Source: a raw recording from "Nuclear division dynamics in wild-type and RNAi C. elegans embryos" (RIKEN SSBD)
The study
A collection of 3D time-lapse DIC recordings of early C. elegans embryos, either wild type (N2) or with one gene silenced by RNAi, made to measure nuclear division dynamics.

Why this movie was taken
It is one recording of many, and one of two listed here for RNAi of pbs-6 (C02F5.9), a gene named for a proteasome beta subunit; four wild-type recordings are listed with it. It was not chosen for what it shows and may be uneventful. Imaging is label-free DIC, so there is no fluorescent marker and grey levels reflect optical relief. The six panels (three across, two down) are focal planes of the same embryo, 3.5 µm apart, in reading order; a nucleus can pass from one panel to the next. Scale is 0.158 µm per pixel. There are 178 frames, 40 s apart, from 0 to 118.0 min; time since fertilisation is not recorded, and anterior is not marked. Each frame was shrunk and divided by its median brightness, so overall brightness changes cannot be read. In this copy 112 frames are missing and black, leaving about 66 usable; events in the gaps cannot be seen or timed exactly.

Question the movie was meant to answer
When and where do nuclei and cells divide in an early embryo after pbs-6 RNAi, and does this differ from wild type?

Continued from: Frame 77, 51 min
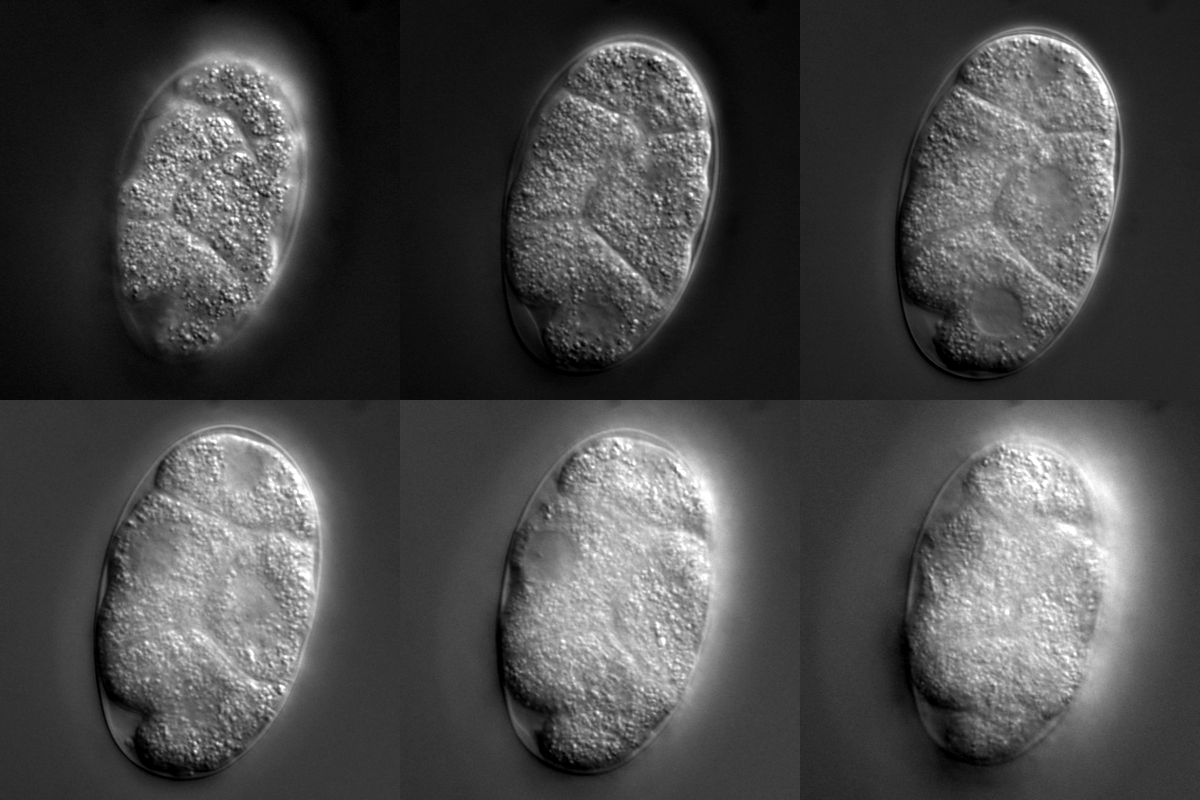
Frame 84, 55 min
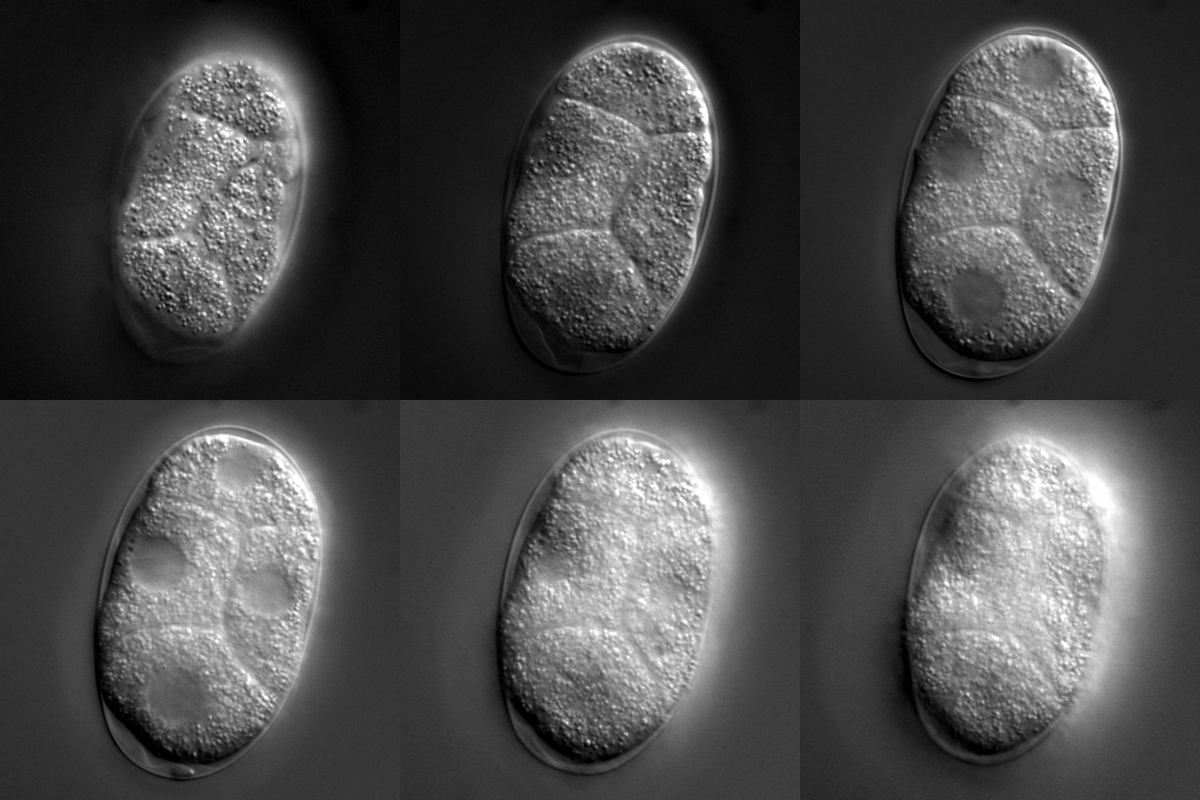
All four cells are now in interphase with well-formed nuclei, and ABa's anterior notch proves to have been a transient contraction. It shallows by 52 min and is gone by 55 min, leaving no partition and an intact nucleus in that cell. ABa draws back from the shell into a smooth dome, probably as local actomyosin tension spreads evenly or subsides.

The P1 daughters catch up with the AB daughters. By 55 min EMS's broad, soft nuclear area has become a compact, sharply bounded nucleus at mid-depth, and P2's small nucleus has a clearer edge. ABp's nucleus has risen from the deeper planes to mid-depth while staying near its free cortex, probably carried by microtubules and dynein. P2 looks the smallest of the four cells and EMS larger, fitting an unequal P1 division.

No envelope has visibly broken down at least 12 min after AB cleaved. In three wild-type recordings of the same collection, AB's daughters complete their next division about 14 min after birth, so these cells are already running late, though temperature is unrecorded.

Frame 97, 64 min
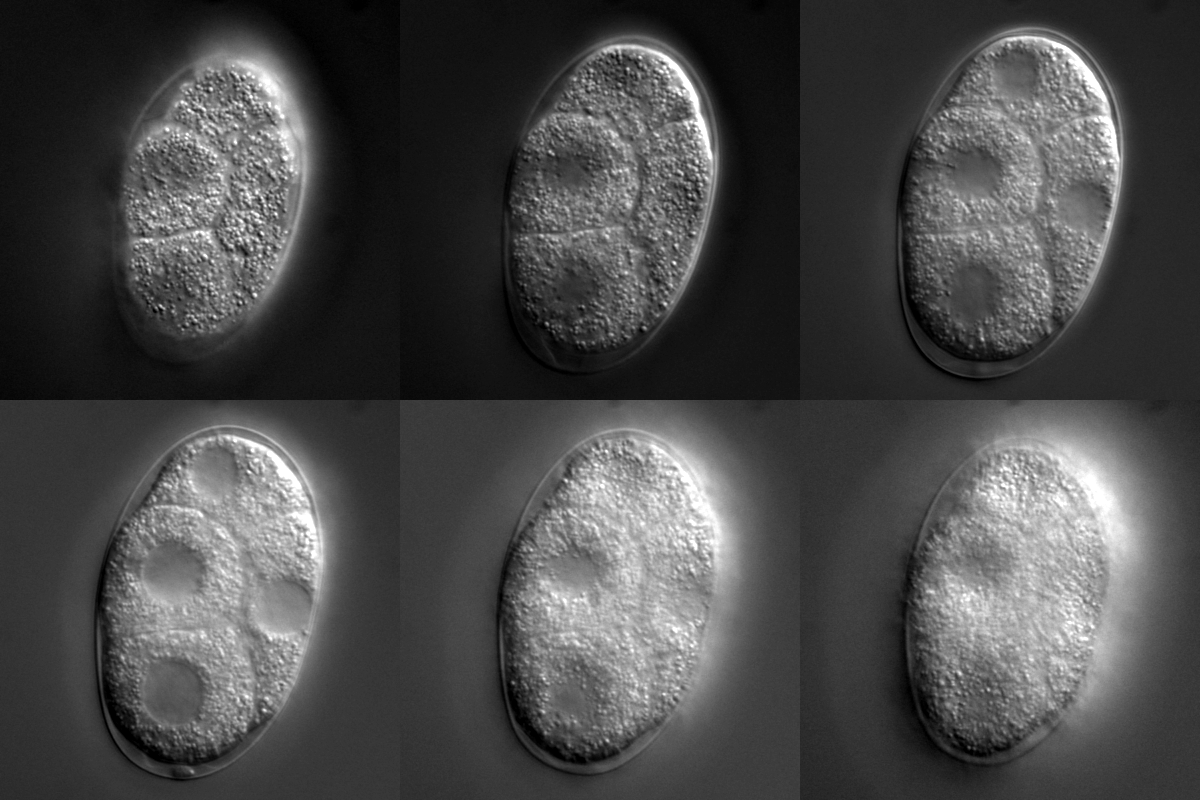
All four cells are still in interphase or prophase, but ABa and ABp appear to be closest to mitosis. Their nuclei have enlarged and moved toward the cell centres, keeping sharp borders at mid-depth, so their envelopes still look largely intact. Blurrier yolk-poor zones lie above and below each nucleus, reaching both outermost planes in ABp. These may be centrosomal regions stacked in depth, as expected of AB spindles preparing for their usual left–right division, although out-of-focus nucleus could contribute.

Both AB cells fill out: their shared boundary straightens and ABp bulges into P2 and EMS, perhaps as cortical tension rises. The EMS nucleus presses closer to its free cortex, while P2's moves toward its ABp-side flank, probably carried by microtubules and dynein; both remain sharply bounded.

AB's daughters have gone at least 21 min without visible envelope breakdown, longer than typical wild-type timing. This strengthens the case for a slow interphase, but temperature or imaging stress could explain it as readily as pbs-6 depletion.

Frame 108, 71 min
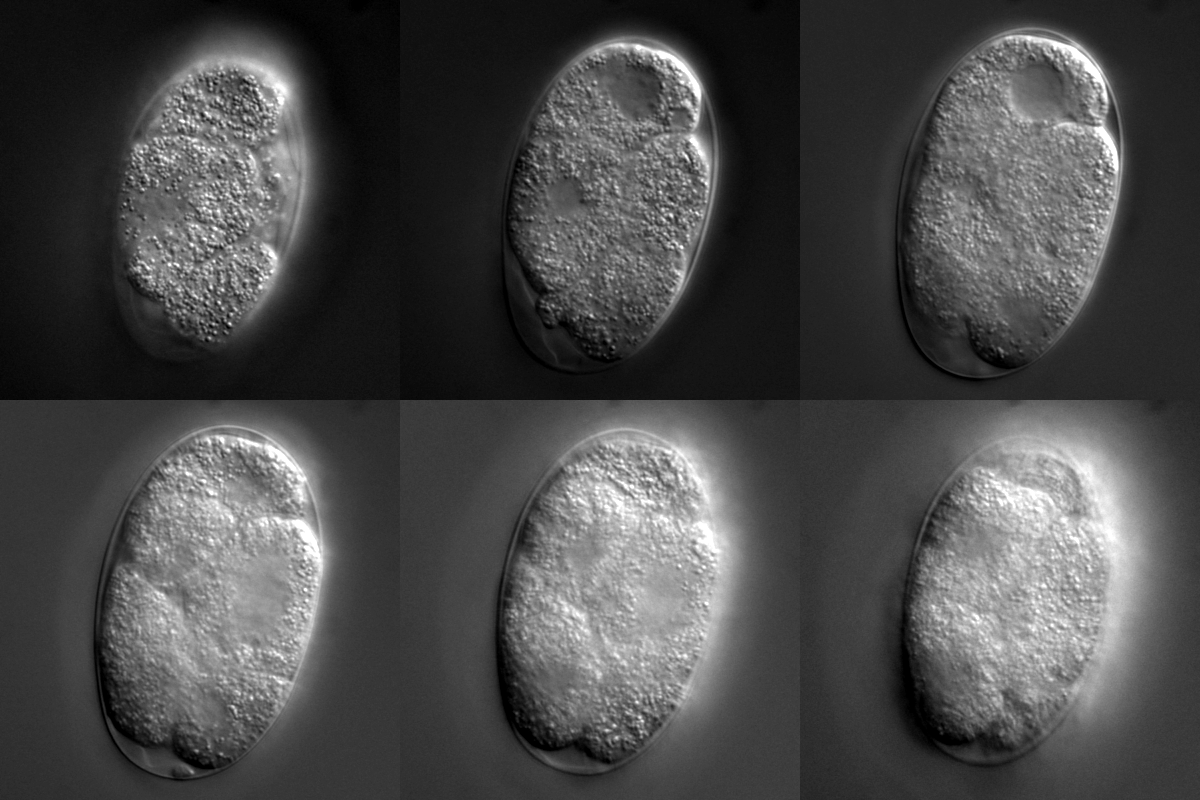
ABa and ABp go through mitosis and begin dividing in depth, with EMS following and P2 still in interphase or prophase. By 69 min both AB nuclei have lost their sharp outlines, so their envelopes probably broke down between 64 and 69 min. Each cell has yolk-poor areas in shallow and deep planes, supporting the earlier reading of stacked spindle poles. By 71 min ABa is cleft at the anterior end, with an oblique boundary separating a deep daughter from a shallower one, as in the left–right skew of wild type. ABp's yolk-poor areas have also separated in depth, but its partition is unclear.

EMS's nucleus enlarges by 69 min, then blurs into a broad clear area, suggesting recent envelope breakdown. P2's nucleus stays sharp but shifts to shallower planes, probably as dividing neighbours push the cell.

Mitosis is brisk and ordered, while AB's daughters took roughly 28 min between cleavages, so any delay lies mainly in interphase.

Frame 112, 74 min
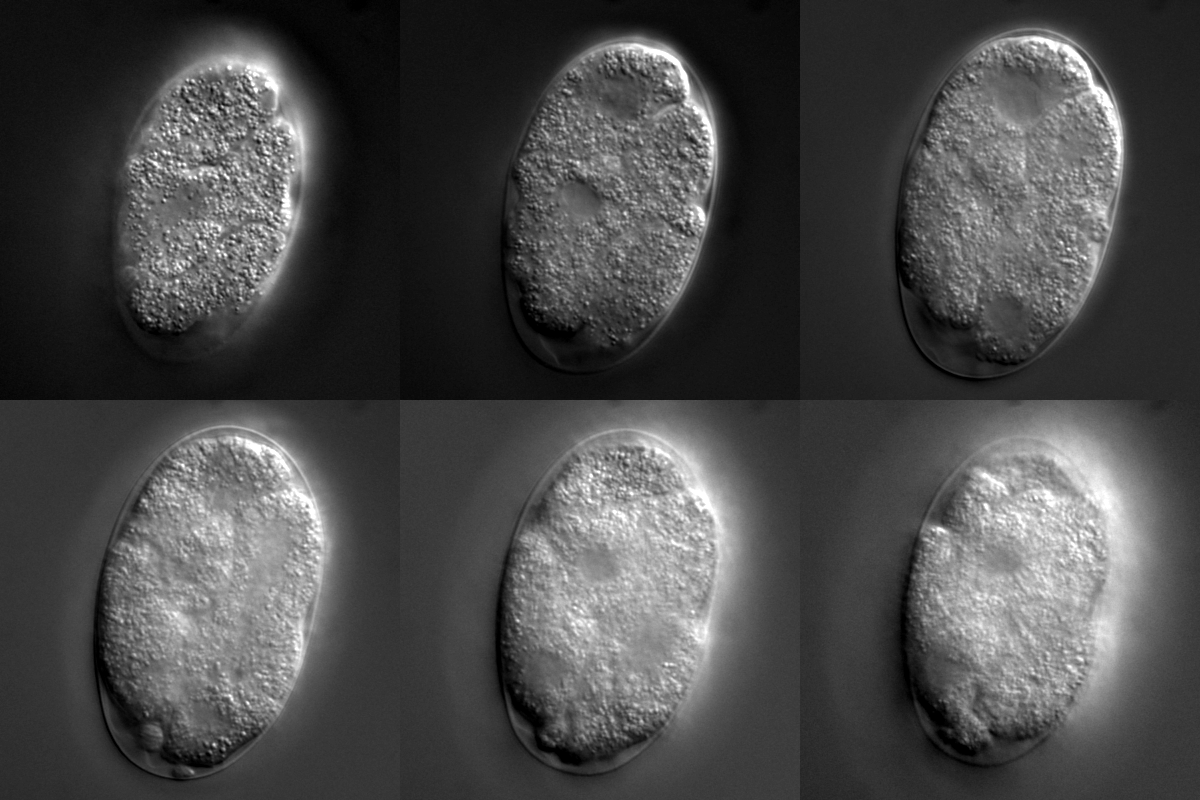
ABa and ABp leave mitosis, EMS probably passes through anaphase, and P2 begins to enter mitosis. Smooth, rounded zones sharpen in shallow and deep planes of both AB lineages, most clearly in the shallow ABp daughter. Nuclear envelopes are therefore probably re-forming around separated chromosome sets, strengthening the case that ABp divided in depth too, although its partition stays indistinct. The anterior cleft between ABa's daughters shifts and becomes shallower in some planes as the cells broaden, consistent with relaxation after cytokinesis.

EMS's yolk-poor zone lengthens along its free flank, and its contact with P2 slides posteriorly. An elongating, tilted spindle would explain both; no completed EMS partition is clear.

P2's nucleus keeps a sharp outline through 72 min, then becomes angular and blurred by 74 min, probably marking envelope breakdown. P2 still enters last, so reduced pbs-6 function, if effective here, has not erased lineage-specific timing or blocked mitotic exit.

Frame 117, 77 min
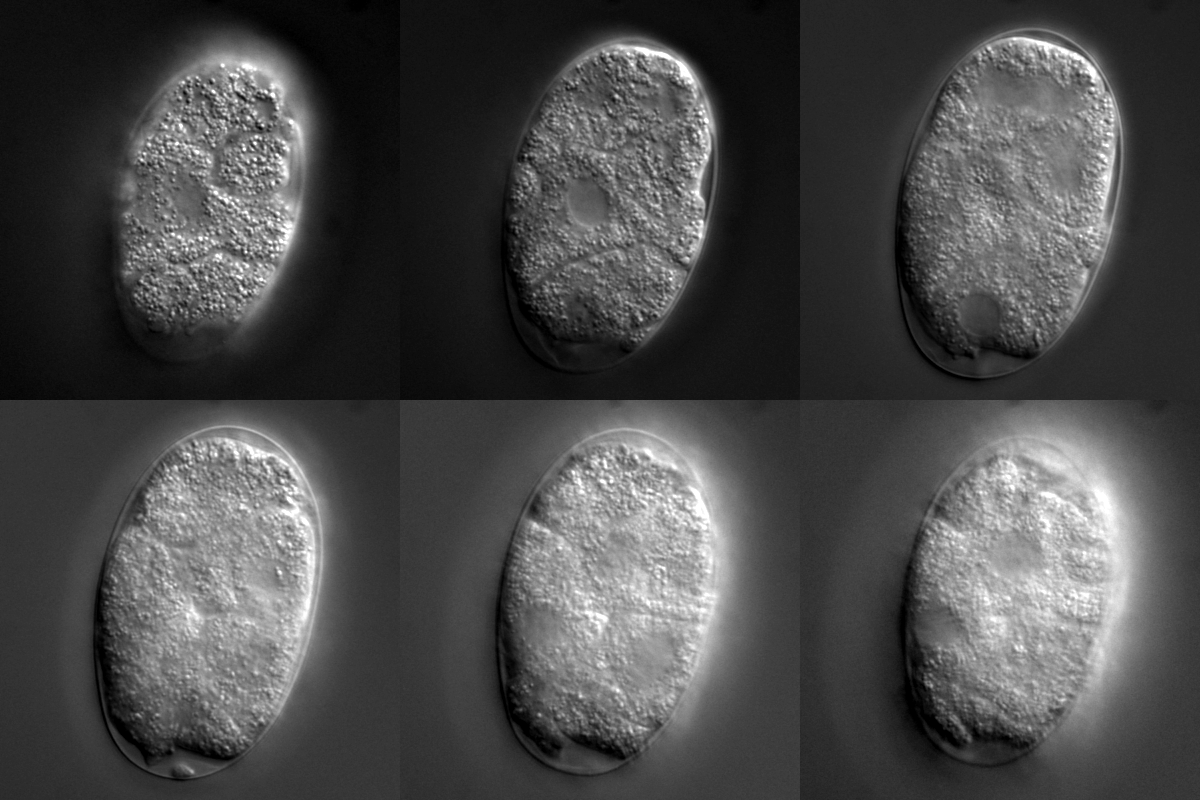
EMS probably completes cleavage into E and MS, while P2 passes through mitosis and AB's four daughters enter interphase. By 77 min a transverse boundary cuts inward from EMS's free flank in the middle-to-deep planes. Yolk-poor areas lie on either side of it, the posterior one shallower (probable E) and the anterior one deeper (probable MS), which fits the tilted spindle suspected earlier.

The shallow ABa and ABp daughters now have sharp, smooth nuclei and a clear curved boundary between them, while the deep pair's nuclei are fainter. This confirms ABp's division, so the embryo probably has seven cells. Each deep daughter lies more posterior than its sister, suggesting that the deep side is the right, as in wild-type skew.

P2's clear area broadens across the cell without a partition, consistent with a developing spindle. EMS took about 30 min between cleavages, so slow cycling is not confined to AB, though temperature or imaging stress could still explain it.

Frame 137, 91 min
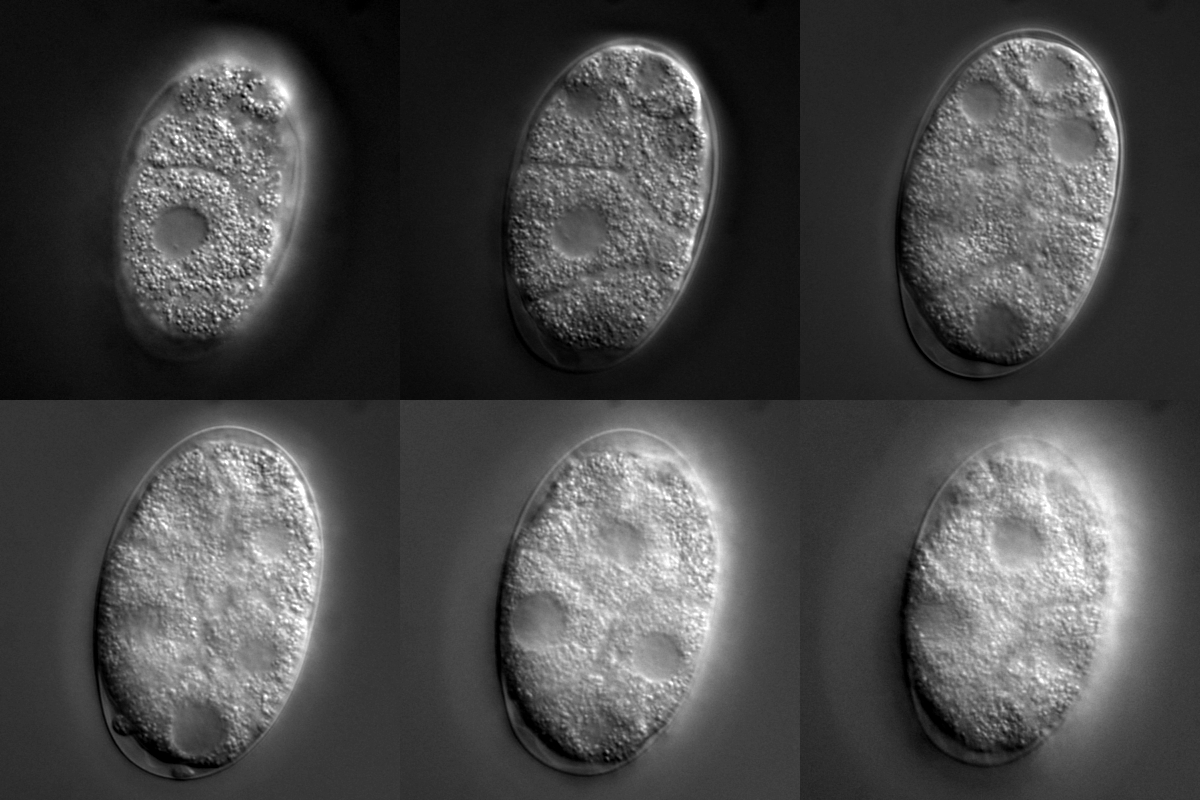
P2 divides into C and P3, bringing the embryo to eight cells, and then the whole embryo settles into interphase. By 79 min a deep cleft splits the posterior end across several planes, roughly 5 min after P2's probable envelope breakdown, so mitotic exit is again brisk. The smaller daughter, beside E, is probably P3, while C lies against ABp's shallow daughter, ABpl. This fits the wild-type reversal of P2 polarity, which keeps the germline precursor next to the gut precursor.

By 86 min both daughters have rounded nuclei and the cleft has largely closed, as expected when cortical tension falls and adhesion compacts the cells. ABal's notch at the anterior tip also vanishes without a partition, so it was probably another transient contraction.

By 91 min eight sharply bounded nuclei are visible. ABpl's has enlarged and moved shallower. AB's descendants have gone roughly 17–20 min since cleavage without visible envelope breakdown, consistent with slow interphase but not proof of a pbs-6 effect.

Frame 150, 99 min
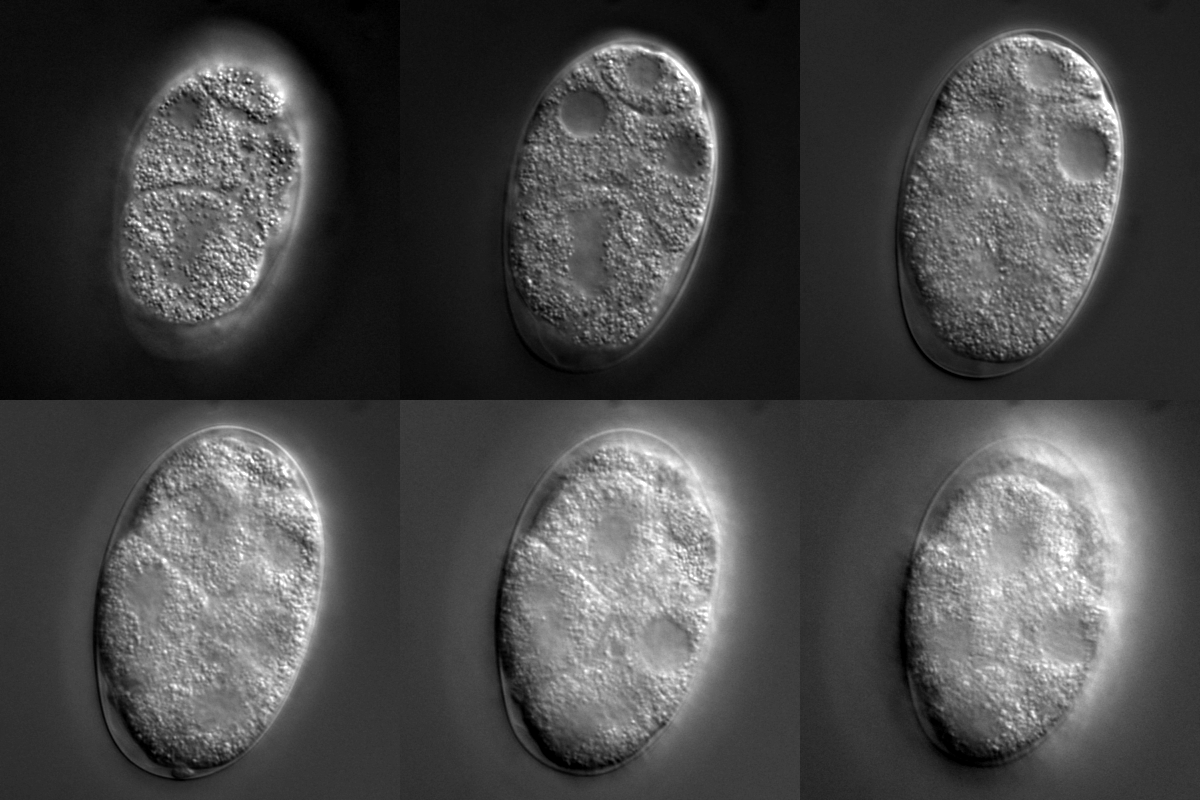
The four AB granddaughters enter mitosis nearly together, while MS, E, C and P3 remain in interphase or prophase. At 93 min all four AB nuclei are still large and bounded. By 99 min each has become a blurred yolk-poor zone, so their envelopes probably broke down within this gap. The other four nuclei keep clear edges, fitting the usual synchrony within AB and its lead over the slower lineages.

Probable ABpl's clear zone is stretched along the embryo's long axis, suggesting a spindle in metaphase or anaphase. No AB partition is visible. ABpl had already spread forward over ABal, whose nucleus shifted deeper. ABpr and ABar also bulge apart at a flank notch, and ABpr draws back from the shell, probably as cortical tension rises.

AB granddaughters spent roughly 22–28 min between cleavage and envelope breakdown. This extends the slow cycling, but coordinated mitotic entry argues against a general arrest; temperature or imaging stress remains a possible cause.

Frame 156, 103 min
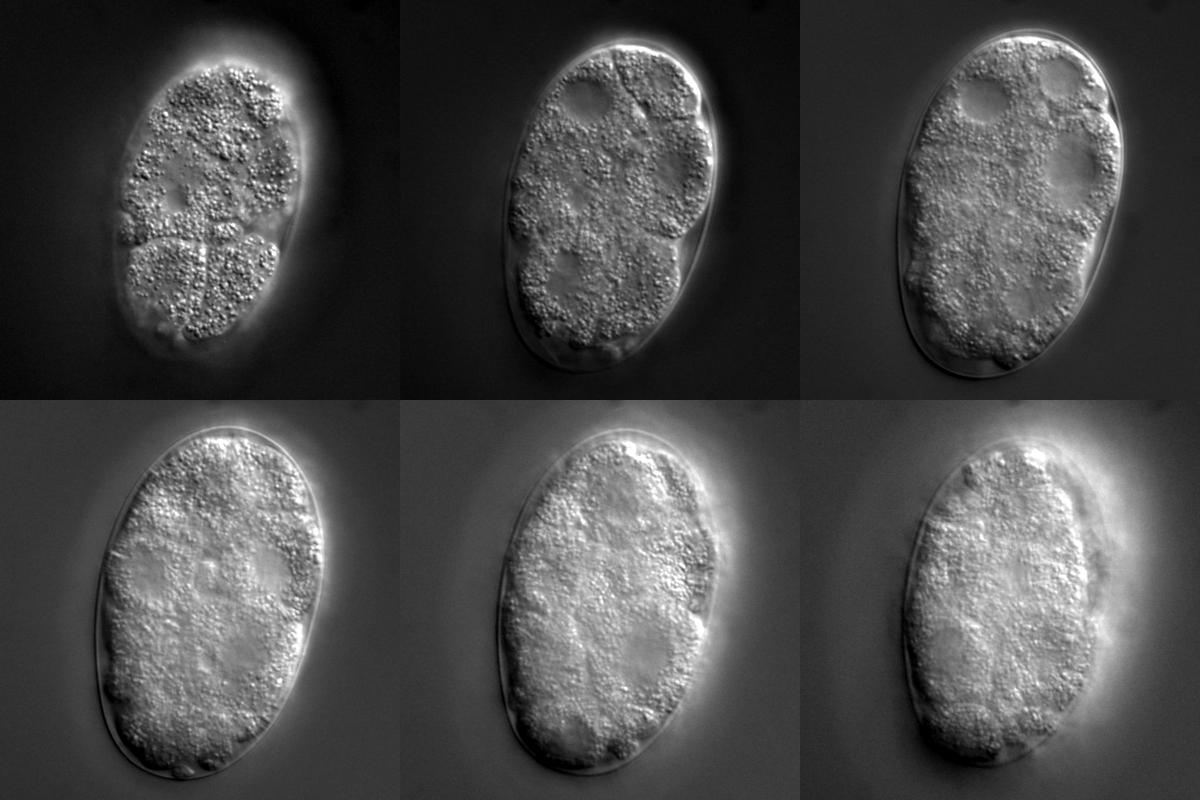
The AB granddaughters leave mitosis and cleave, while MS and E follow them in. Probable ABpl's long clear zone has given way to separate yolk-poor areas on either side of a new transverse boundary at mid-embryo, confirming a spindle along the long axis. A longitudinal partition now also separates two shallow anterior cells: probably ABpl's anterior daughter and a neighbouring AB cell, perhaps an ABal daughter. Notches on both flanks suggest recent furrowing and high cortical tension. Divisions among the deep AB cells are not clear, so the total cannot be counted.

MS and E nuclei have become broader and blurred, probably marking envelope breakdown between 99 and 103 min. C and P3 keep bounded nuclei, preserving the late timing of the P2 lineage. C shifts deeper and posteriorly, and its boundary with P3 swings toward the long axis, probably as ABpl's posterior daughter presses against it.

AB cleavage within about 10 min of the last intact nuclei again argues against a strong block to mitotic exit.

